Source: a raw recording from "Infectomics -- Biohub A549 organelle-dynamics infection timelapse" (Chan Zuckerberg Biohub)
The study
Live human lung adenocarcinoma cells (A549) carrying fluorescent reporters are filmed by light-sheet fluorescence and label-free microscopy to follow organelles and cell state with or without flavivirus. With this marker, 16 fields of Zika virus at MOI 5 (well B4) and 4 uninfected fields (well A4) were recorded.

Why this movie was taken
It is one Zika field from well B4, part of a systematic collection and not chosen for what it shows. Left, fluorescence: green is G3BP1, a cytosolic protein that gathers in stress granules; magenta is pAL17, a viral infection reporter. From general knowledge, not the record, such sensors are anchored in the endoplasmic reticulum and enter the nucleus once cut by the viral protease. Right, label-free phase of the same field, one plane. 67 frames, 30 min apart, 3 to 36 h after infection (taking the archive's 'hours post perturbation' as the first frame); 0.227 µm per pixel. Fluorescence is a projection that may not span the cells' whole depth, shown at gamma 0.7 and fixed contrast; the brightest parts can saturate. Bleaching, drift and focus are uncorrected. Fields of one well may overlap, so they are not independent replicates.

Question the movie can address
Do the distributions of G3BP1 and the infection reporter, and cell shape and number, change over time, and if so when and in which cells?

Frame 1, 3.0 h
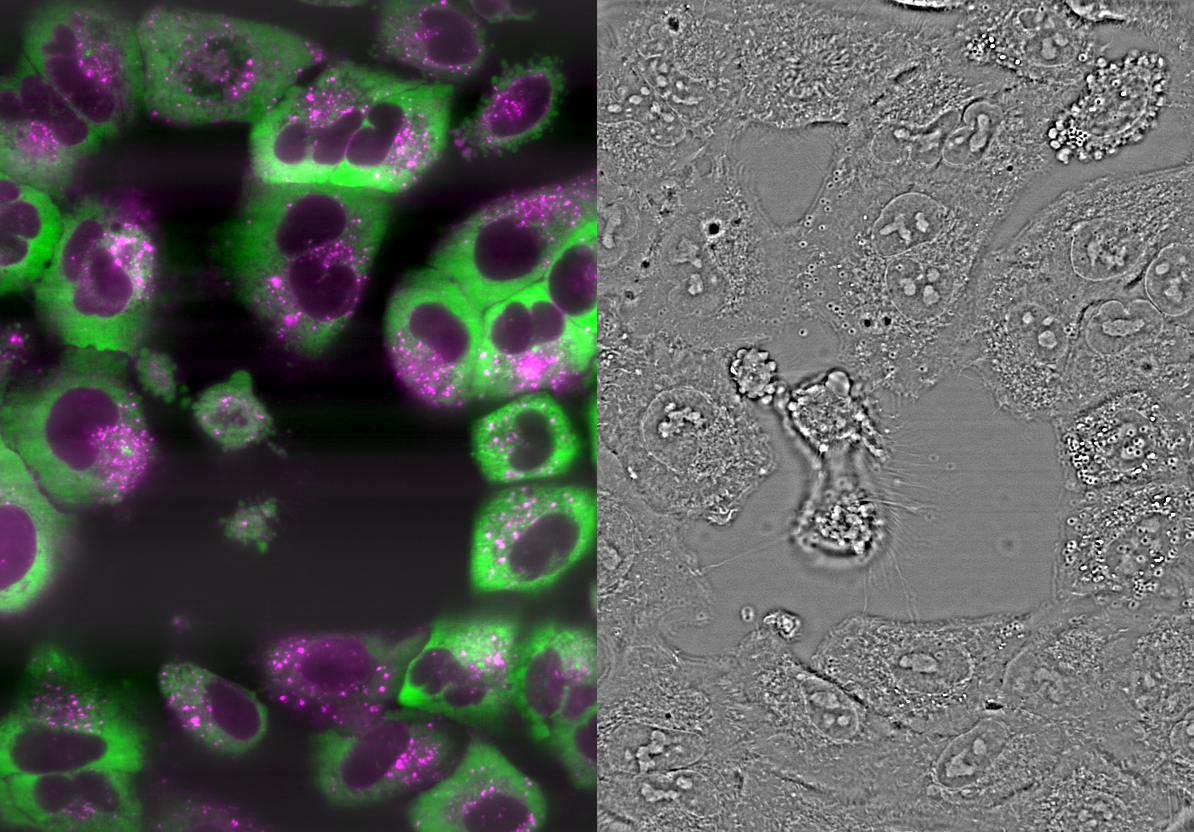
These are A549 lung epithelial cells, growing as a patchy sheet around open, cell-free gaps, and the experiment asks how Zika virus changes them. Zika enters by endocytosis and translates its RNA at the ER, where its protease cuts the viral polyprotein. In other work, an ER-anchored reporter cut by flavivirus proteases, Zika's included, moved into the nucleus [PMC9640912]; pAL17 probably works the same way. G3BP1 is an RNA-binding protein that condenses with stalled mRNAs into stress granules when translation initiation is blocked; Zika often restrains that response [PMC6613768].

At 3 h most cells look unconverted. G3BP1 fills the cytosol and is excluded from nuclei, at levels that differ widely between neighbours, with no clear stress granules. The reporter sits in puncta, often clustered beside the nucleus, probably in endolysosomes or aggregates rather than smooth ER, while nuclei hold only a faint haze. Uninfected fields look much the same, so nothing here shows which cells carry virus.

Several cells have paired or lobed nuclei, as uninfected cells do too. In the gap, two rounded, blebbing bodies held by retraction fibres and joined by a bridge are probably one cell in late cytokinesis. Another rounded cell by the upper gap is blebbing, and two at the large gap's edge are packed with vesicles; earlier stress or handling is likelier than Zika this soon.

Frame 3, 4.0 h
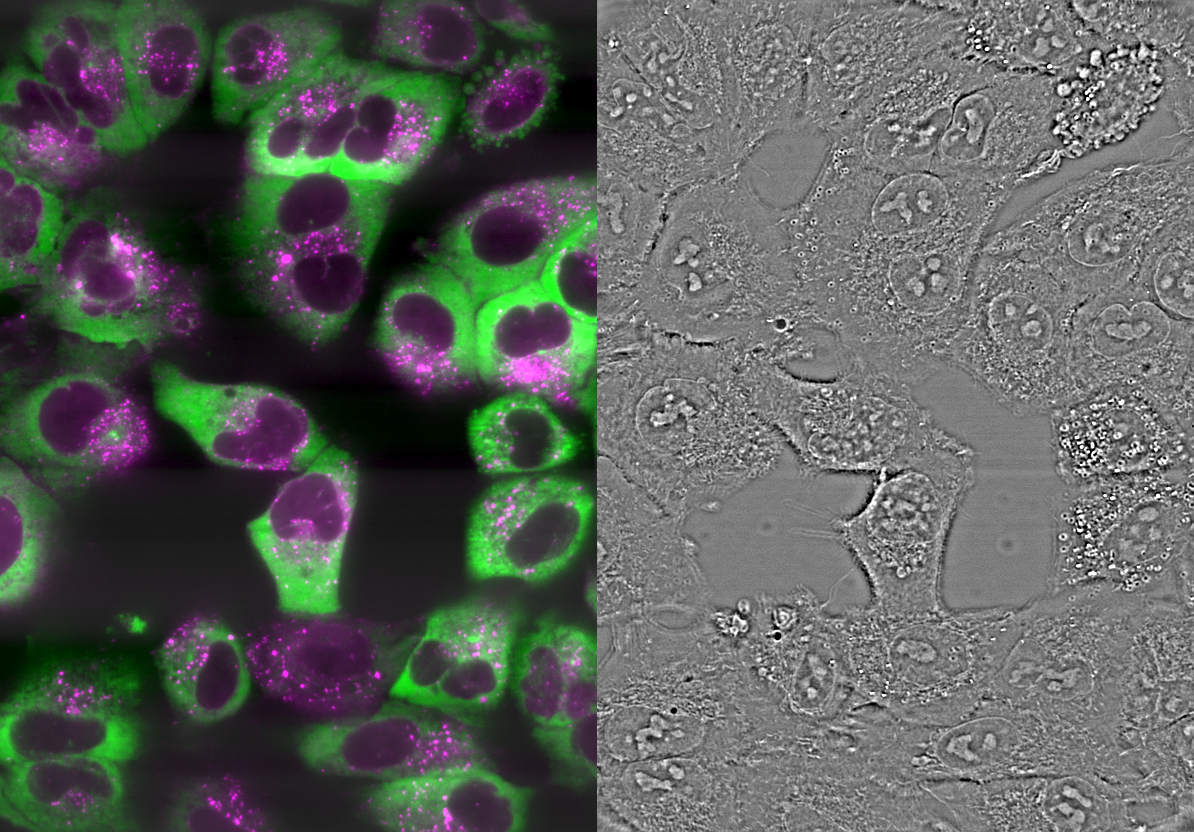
Cells are still cycling an hour into the recording. The bridged, blebbing pair in the gap is one cell finishing cytokinesis: its two rounded halves respread within 30 minutes into flat sister cells that stay in contact and extend into the gap. Respreading is probably driven by relaxing cortical tension, with adhesions re-forming, perhaps along the old retraction fibres.

A second cell, at the top of the sheet, lacks a clear nucleus at 3.0 h, has two separating chromosome masses (anaphase) at 3.5 h, and has become two daughters with re-formed nuclei at 4.0 h. G3BP1 is again excluded from these nuclei and stays diffuse, with no clear stress granules.

The gap daughters' nuclei hold somewhat more reporter haze than many neighbours. Mixing during open mitosis, with capture as the envelopes re-formed, could explain this, so it is not evidence of viral protease. The vesicle-packed pair and the blebbing cell by the upper gap are still present.

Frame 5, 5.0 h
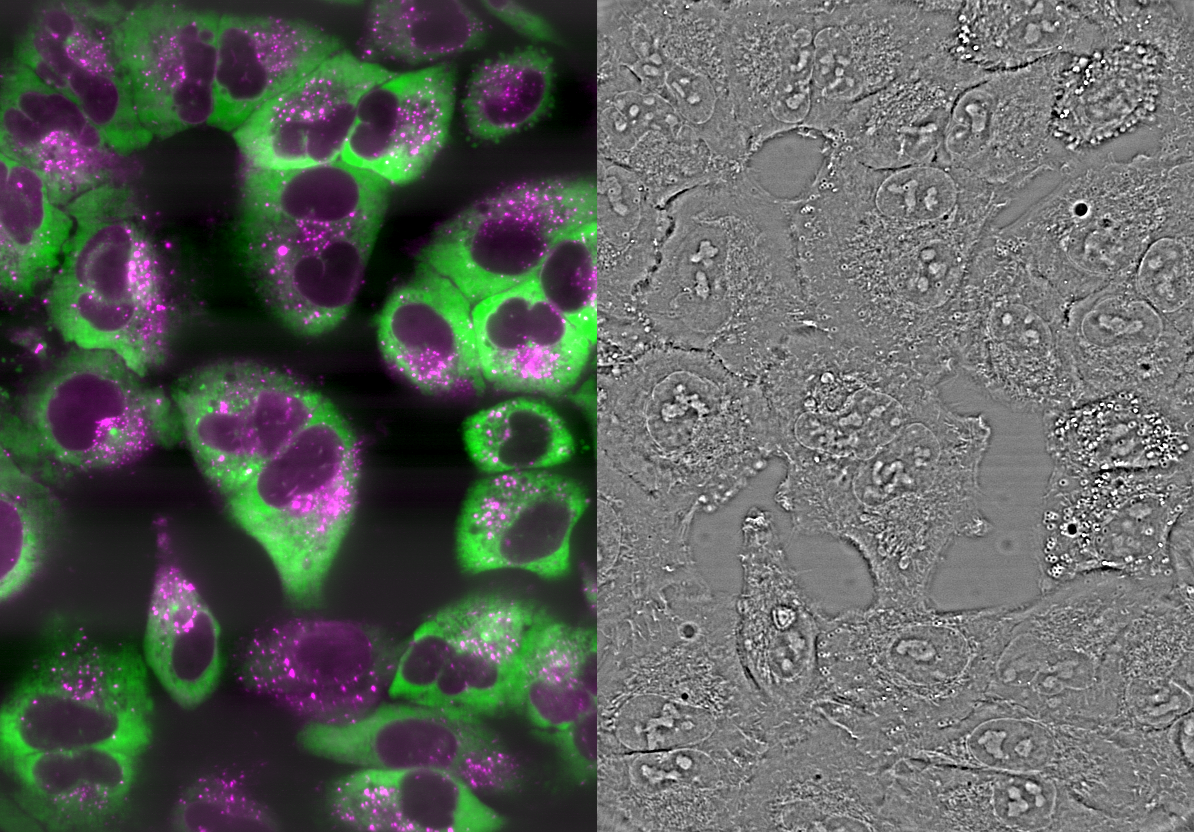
The newborn cells are settling into G1. The gap daughters have spread further and pressed together, their nuclei now almost touching, and the sheet around them has narrowed or closed parts of the open space. In the lower daughter the reporter puncta have regathered beside the nucleus, probably by microtubule transport toward the re-formed centrosome and Golgi region. A few bright G3BP1 spots have appeared in the upper daughter, some overlapping reporter; they are too few and too local to call a stress-granule response.

At the lower edge of the gap a compact cell has elongated and sent a thin protrusion into the space, concentrating its puncta on that side. This looks like migration into free substrate.

The blebbing cell by the upper gap is calmer, with fewer, smaller blebs; its cortex is probably re-attaching to the membrane. The vesicle-packed pair is still present. No cell shows a clear new nuclear reporter rise, so protease activity remains undetected.

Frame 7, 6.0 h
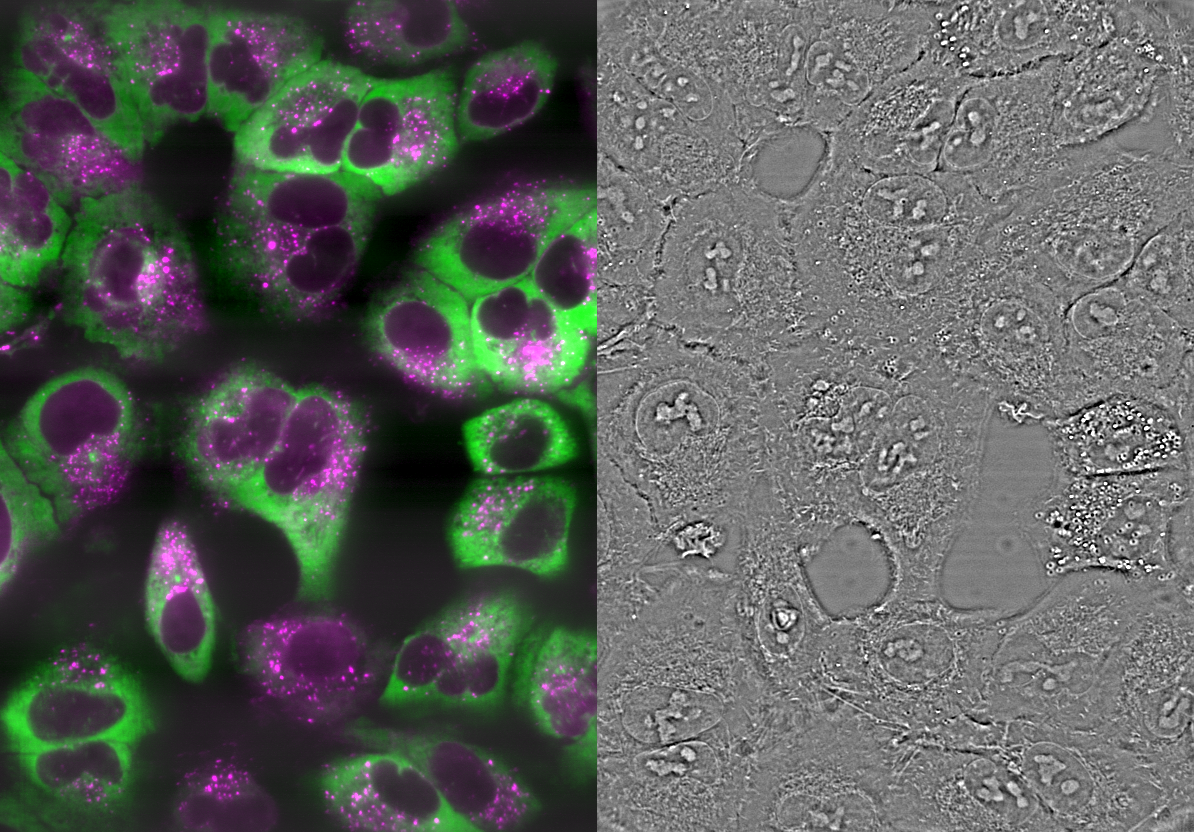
The cells are still recovering and rearranging rather than showing a visible response to virus. The blebbing cell by the upper gap still has blebs at 5.5 h, but by 6.0 h its margin is smooth and flatter, so its cortex has probably re-attached and adhesions have re-formed. The sheet now surrounds the lower-left gap as a rounded hole with a smooth concave margin, as expected if cells crawl in or pull on shared edges. The spindle-shaped cell there has withdrawn its thin protrusion, so that exploratory extension was short-lived.

The gap daughters' reporter puncta are spreading out again, so the regathering I described was not lasting, and their bright G3BP1 spots have mostly faded. The cell to their left keeps a single G3BP1 focus within its juxtanuclear reporter cluster, perhaps near the centrosome or in an aggregate; one focus is not a stress-granule response.

The vesicle-packed pair persists. No nucleus gains clear reporter, so protease activity remains undetected.

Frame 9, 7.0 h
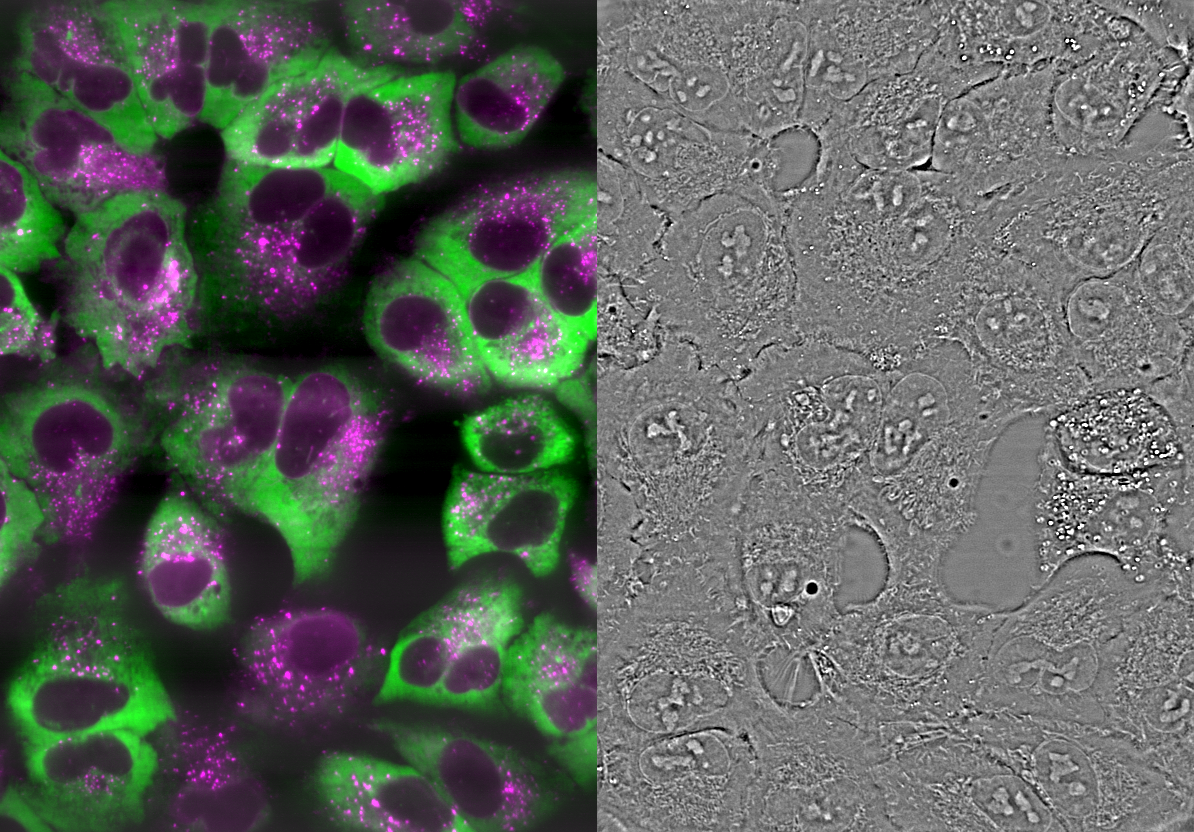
The sheet is closing some spaces while tension opens others, and there is still no visible viral response. The spindle-shaped cell beside the lower-left gap, having withdrawn its protrusion, is now spreading broadly: it widens at 6.5 h and by 7.0 h its nucleus is broader and its body has reduced the round hole to a half-moon. Actin-driven lamella growth and new adhesions probably flatten it. Its reporter puncta stay clustered on the same side of the nucleus. The upper gap also narrows.

Just below this cell, a small opening appears at 6.5 h with straight strands fanning across it, probably retraction fibres left as neighbours pulled apart. A concave edge likewise forms beneath the vesicle-packed pair. That pair survives, its upper member more rounded.

The central daughters extend a thin G3BP1-containing sheet up and left. Streaks over their nuclei are probably reporter in envelope folds or overlying membranes, not cleaved reporter. G3BP1 remains mostly diffuse, and no nucleus shows a convincing reporter rise.

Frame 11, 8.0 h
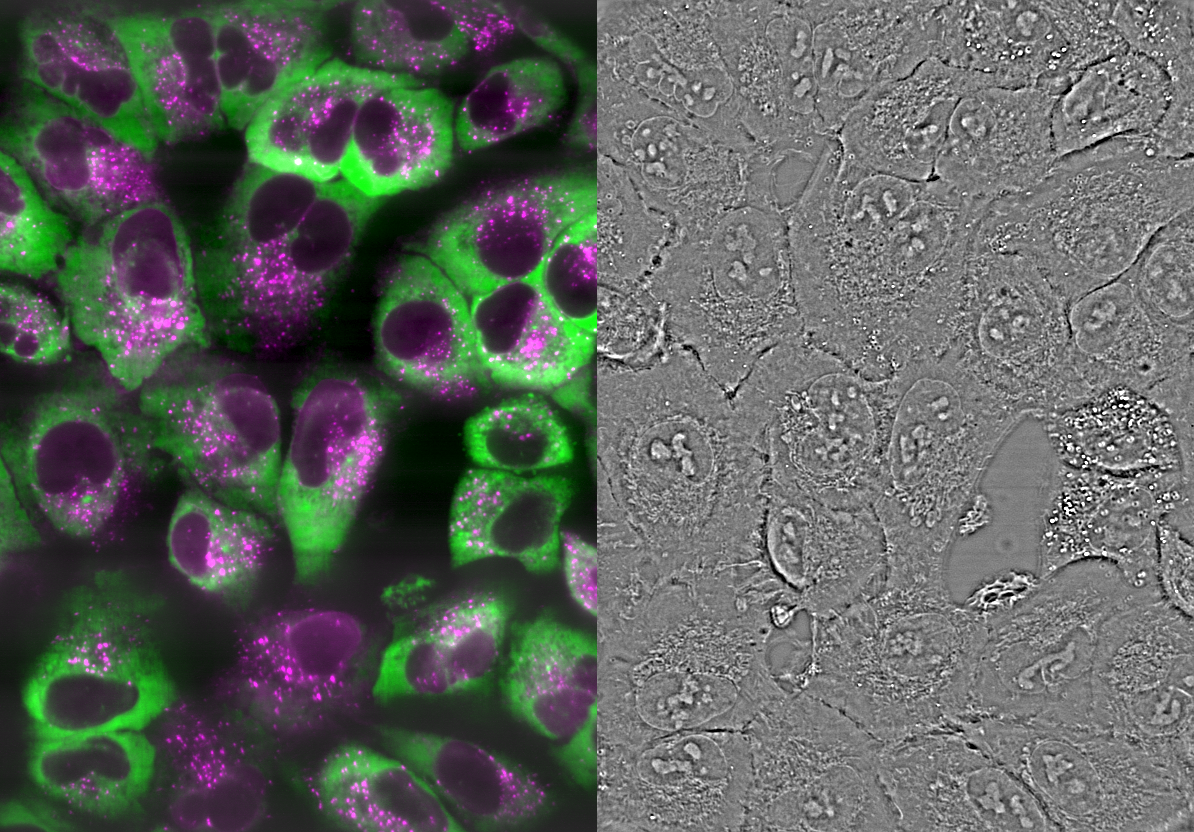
The sheet is still closing its gaps by migration, with no visible viral response. The spreading cell beside the lower-left gap shrinks the opening to a sliver by 7.5 h and seals it by 8.0 h. As it advances, its nucleus shifts to the opposite side and elongates, while its reporter puncta move from above the nucleus to the side facing the former gap. This suggests front-rear polarisation, probably with actomyosin positioning the nucleus rearward. Strands behind it look like retraction fibres from a detaching rear.

The upper gap narrows, and the small opening with strands contracts, so it was not a lasting tear. At 8.0 h, ruffled or blebby structures appear at the edge of the large gap; the lower one contains G3BP1, so it is cytoplasm, probably an unstable, folding protrusion.

The central daughters' nuclei move apart as each cell polarises separately. The neighbouring cell's juxtanuclear G3BP1 focus remains isolated, and no nucleus shows a convincing reporter rise.

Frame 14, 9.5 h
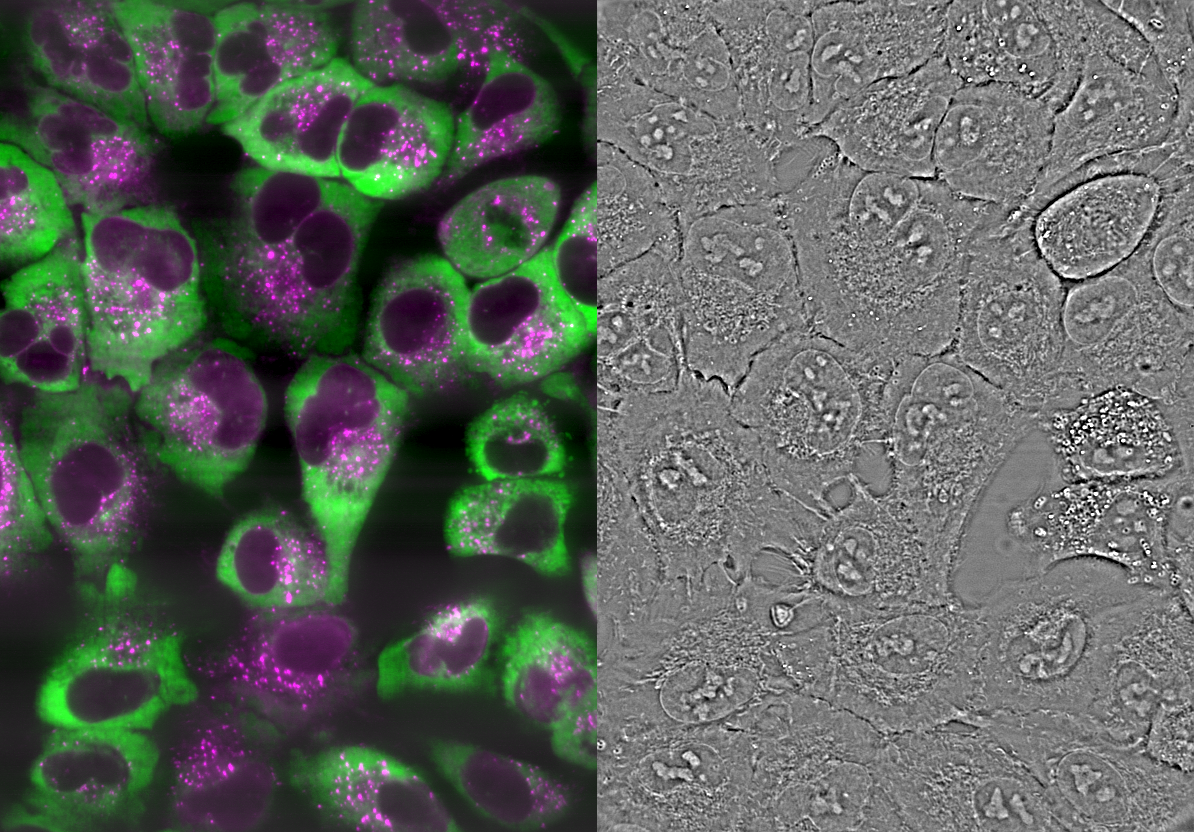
A new cell has entered mitosis, so at least some cells in this Zika-exposed culture can still pass into M phase. The upper cell of the tight cluster on the right is flat with an intact nucleus at 9.0 h. By 9.5 h it has become a compact oval with a thick phase rim, and its nuclear outline is gone. G3BP1 now fills most of the cell around a small excluded central zone, probably condensed chromosomes, with reporter puncta on either side. Cortical tension and loosened adhesions probably drive the rounding. This looks like prometaphase or metaphase; no anaphase is visible. G3BP1 stays diffuse, without stress granules.

The central daughters continue to polarise. The right one draws out a tapering G3BP1-filled tail, while its nucleus becomes lobed around a juxtanuclear reporter cluster. A small opening appears between them by 9.5 h.

The ruffled structures are gone by 8.5 h, supporting an unstable protrusion. The vesicle-packed pair survives, its upper nucleus now crescent-shaped, perhaps compressed by vesicles. No interphase nucleus shows a convincing reporter rise.

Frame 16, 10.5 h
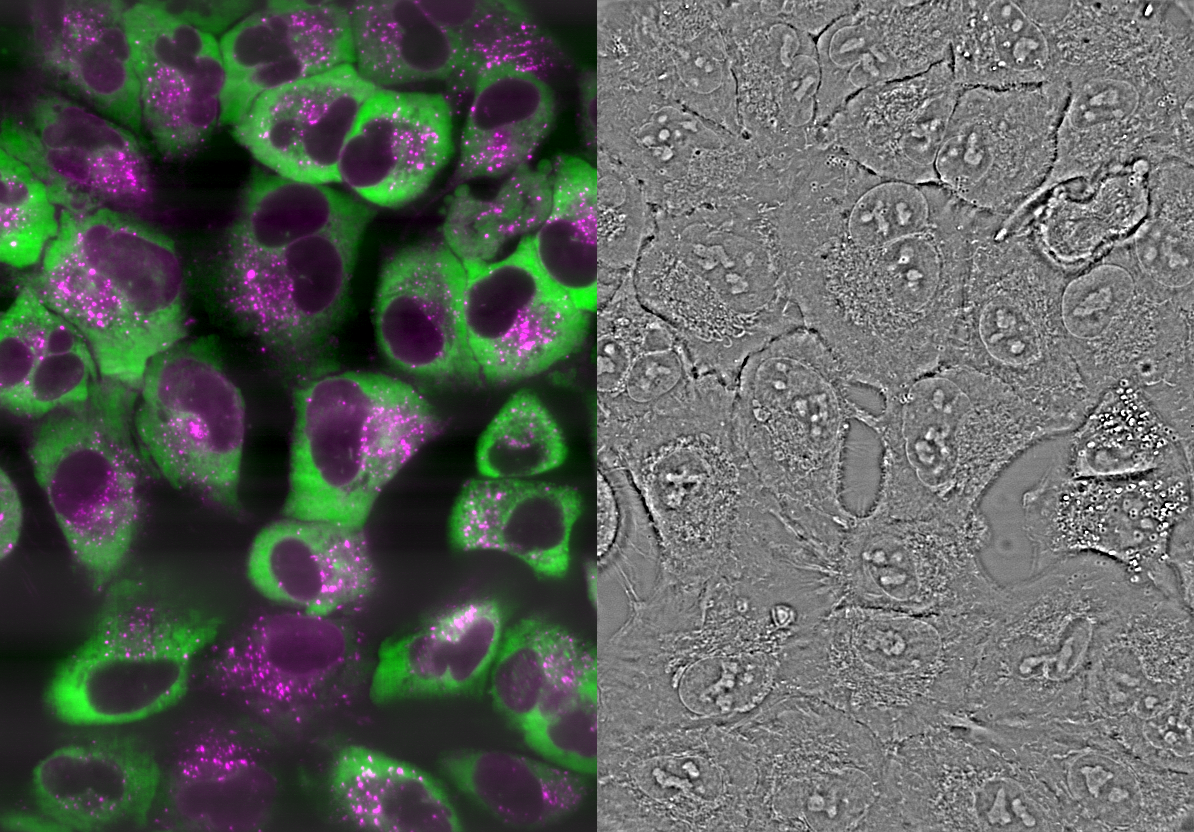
The mitotic cell on the right is remodelling its cortex, probably at mitotic exit. At 10.0 h it rounds up further, with G3BP1 around a small excluded centre. By 10.5 h it is irregular, indented on one side and blebbing, and its G3BP1 looks dimmer and patchy. Anaphase or cytokinesis with cortical blebbing would fit, but two chromosome sets cannot be resolved, so failed division or early death remains possible. At the left edge another cell pulls in, exposing strands at 10.0 h and a rounded margin by 10.5 h; it may be entering mitosis, but most of it is out of view.

The right central daughter retracts its tail into a broad base, while its reporter cluster moves from below the nucleus to the side. The left daughter now tapers, and the opening between them enlarges as they pull apart. Its reporter gathers into a compact juxtanuclear focus.

The upper vesicle-packed cell contracts into a triangle. G3BP1 elsewhere stays diffuse, and no interphase nucleus shows a convincing reporter rise.

